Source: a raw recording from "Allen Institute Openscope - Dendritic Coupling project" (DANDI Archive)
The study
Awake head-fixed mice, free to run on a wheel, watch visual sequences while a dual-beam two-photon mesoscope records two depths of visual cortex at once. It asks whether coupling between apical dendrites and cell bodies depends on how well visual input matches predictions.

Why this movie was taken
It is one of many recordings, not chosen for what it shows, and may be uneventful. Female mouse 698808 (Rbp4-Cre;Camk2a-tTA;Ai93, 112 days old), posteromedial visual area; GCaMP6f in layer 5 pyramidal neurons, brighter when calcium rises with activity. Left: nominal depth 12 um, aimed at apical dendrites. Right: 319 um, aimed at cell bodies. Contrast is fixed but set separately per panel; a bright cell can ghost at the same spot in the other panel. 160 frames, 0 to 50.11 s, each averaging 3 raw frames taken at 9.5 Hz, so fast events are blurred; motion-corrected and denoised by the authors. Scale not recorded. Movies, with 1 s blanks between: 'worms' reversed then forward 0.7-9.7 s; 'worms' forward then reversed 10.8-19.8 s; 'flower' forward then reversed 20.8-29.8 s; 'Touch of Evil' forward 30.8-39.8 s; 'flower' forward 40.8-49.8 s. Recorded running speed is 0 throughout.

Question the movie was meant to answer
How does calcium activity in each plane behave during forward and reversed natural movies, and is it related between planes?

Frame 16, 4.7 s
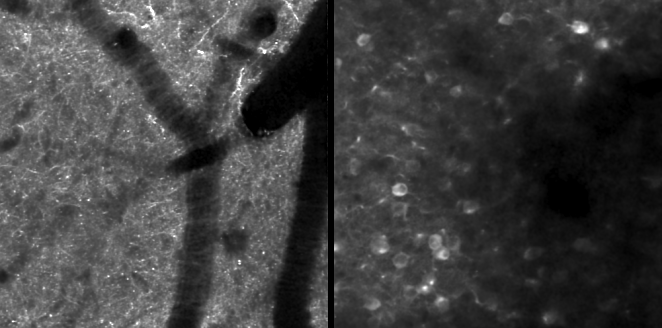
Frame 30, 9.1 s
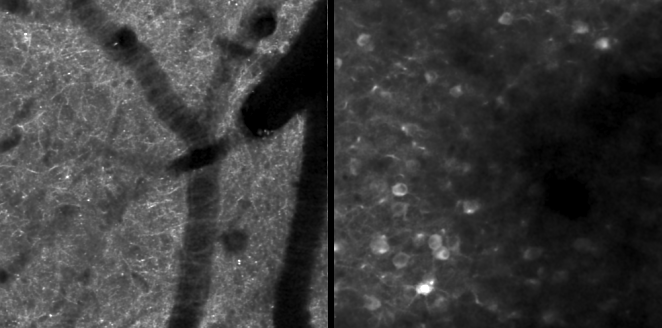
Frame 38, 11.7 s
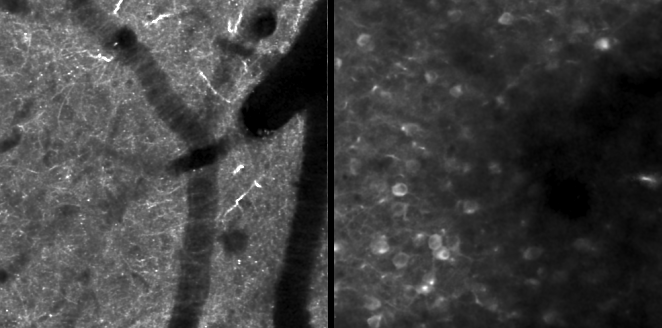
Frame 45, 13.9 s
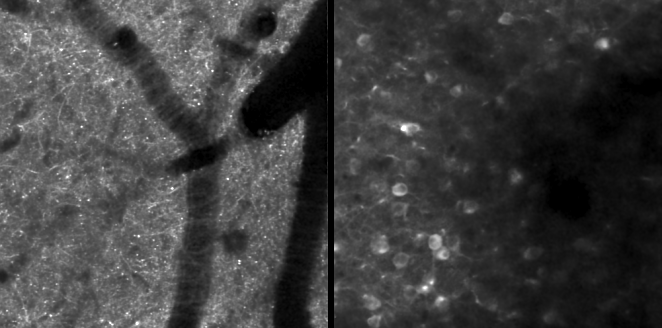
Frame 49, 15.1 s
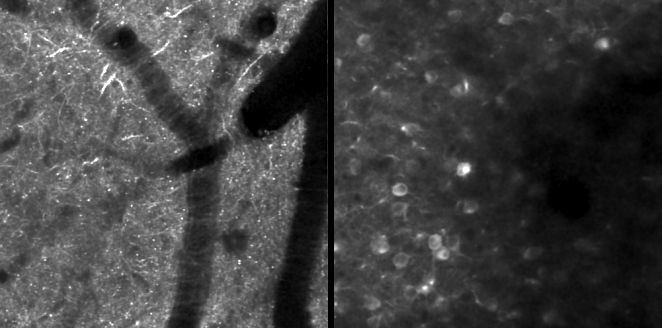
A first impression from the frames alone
Small deep processes, not bright somata, are the reliable partners of layer 1 tuft events. Seen: four sets of layer 1 branches recur (about 4.4/7.9; 7.9/16.1/26.2; 4.7 in part/41.9/47.0; 21.4/35.0/48.8 s), each with its own deep structure. Three of the four partners are compact spots or short processes and one is a body cut by the field edge. The brightest somata (9.1, 18.6, 39.1, 48.5 s) mostly lack a broad tuft, and the widest tuft events (11.7, 32.5, 46.6 s) lack a comparable soma. Inference: the field may mix two populations, deeper cells with broad tufts whose trunks merely cross the 319 um plane, and in-plane somata with sparse or displaced tufts. If so, averaging 'soma plane' against 'dendrite plane' would compare different neurons and could look like weak coupling.

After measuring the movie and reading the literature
Small deep spots light with surface dendrites
In one mouse, four recurring flashes of surface dendrites were each matched by the same small spot or thin process about 0.3 mm below, and two of these four pairs clearly returned two days later, but the data do not show that cell bodies pair less reliably than spots.

What failed comes first. The finding says that small deep processes, not cell bodies, are the reliable partners of surface dendrites. Deciding whether the spots are trunks of those dendrites needs a z-stack, which is not available. The comparison with cell bodies was run, and it does not separate the two. With each event predicted from the others over two days in one mouse, 5 of 39 compact structures and 0 of 13 somata passed (p=0.31), and six threshold settings gave the same answer. Taking each of the six movies alone, 4 of 35 compact structures and 1 of 13 somata passed. Most compact structures have no reliable tuft either.

What is seen is narrower and real. In the main movie 4 of 4 recurring layer 1 patterns have their own repeating deep partner, three spots and one branched process from the left edge. None is a ghost.

Two of these four pairs pass an independent test. In a recording of the same field two days later, tuft C returned twice and tuft D once, 83-95% lit, with their own deep partners, whereas displaced copies of the patterns reached at most 30%. A pair kept across days, and not exchangeable with the other pair, suggests one neuron seen at two depths. That is an inference.

The other two pairs are weaker. Tuft A returned once, but together with C in a broad burst, and a brighter, differently shaped event at A's position had no tuft. Small rises at B's position, and a weak one at D's, also came without their tufts.

Some bright somata do fire with little layer 1 activity (9.1, 39.1 s), but others coincide with large layer 1 events. Known biology explains that variability: in traced layer 5 neurons about 40% of somatic events do not reach the tuft, while almost every tuft event is seen at the soma (PMC6974354). A second population is not required.

Could the processing have made the pairs? Averaging three frames merges events within 0.3 s, so separate neurons firing in one burst look simultaneous; this matters for A, and less for C and D, which repeat apart from each other. The authors' denoising is not described in the record; I assume each plane was processed separately, in which case it could not create matches between planes. Shrinking blurs small spots, so sizes are approximate. The 50 s excerpt gives only two to four events per structure, which is why the soma comparison has little power.

I found no paper on this dataset. What remains new is modest: in one mouse, two spot-tuft pairs can be recognised again after two days in densely labelled tissue.

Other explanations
1. Spots and somata do not differ; compact masks are just more numerous. Not excluded, about 55%. Tests: main plus 803, 5 of 39 compact versus 0 of 13 somata, p=0.31, unchanged over six threshold settings (p 0.31-1.0); each movie alone, 4 of 35 versus 1 of 13, p=1.0; two-event recurrence, 22 of 166 versus 10 of 58, p=0.51. Against the reader: 34 of 39 compact masks also fail.
2. Somatic events often do not reach the tuft. Known for layer 5 (about 40% lost, PMC6974354); explains unpaired somata without two populations; about 50% as a contributor. Soma (132,170) fits: no tuft at frame 18, broad layer 1 activity at 49.
3. In-plane somata have tufts outside the field or below 12 um. Untested.
4. Different neurons firing together. About 15% for C and D; about 40% for A, whose return fell in a broad burst.
5. Ghosts between panels. Rejected for the four pairs, although real ghosts exist elsewhere (660986).
6. Out-of-focus cap of a soma. Possible for B and A.

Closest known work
Nearest: PMC6974354, Francioni 2019, opened in part. Sparsely labelled V1 layer 5 neurons imaged semi-simultaneously at soma, trunk and tuft: tuft highly correlated with trunk, only 1.4% of tuft events without a somatic event, about 40% of somatic events not reaching the tuft. Same: tight trunk-to-tuft matching. Differs: neurons were traced and sparse; here labelling is dense, the area is PM, and pairs are found by co-activity. Left as new: two pairs (C, D) recognised again two days later in dense labelling.
PMC10860604, opened in part: states that somata and dendrites were not recorded in the same neurons.
PMC10192216, opened in part: notes that dendritic planes can include several segments of a neuron and vertically crossing dendrites.
PMC13537764 and PMC13174336: abstracts only. Beaulieu-Laroche 2019 and Kerlin 2019: seen only as cited.

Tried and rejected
- Whole-frame correlation of layer 1 patterns: dominated by quiet frames.
- Single-event matching: several equal candidates per tuft, so not used.
- Two-event recurrence: accepts a shared burst (frames 102-111 of 15985803) and a ghost in 660986; the three-event leave-one-out test was preferred.
- My earlier statement that three pairs returned and that B's tuft and spot were both silent: withdrawn. A is ambiguous, and B's position has small events without tuft.
- Soma-sized partners in 660986 (e.g. 381 px and 181 px tufts): two events each, one (141,101) with a ghost at the same spot, so weak either way.
- One soma-sized mask at day 86, (75,137), passes leave-one-out at 0.93-0.98; it looks elongated and its area varies from 59 to 213 px, so its class is uncertain. It is counted as a soma.
- Day 86 templates: best 0.57 lit; uninformative because depths differ.
- Order of onset between planes: not resolvable at 0.3 s a frame.

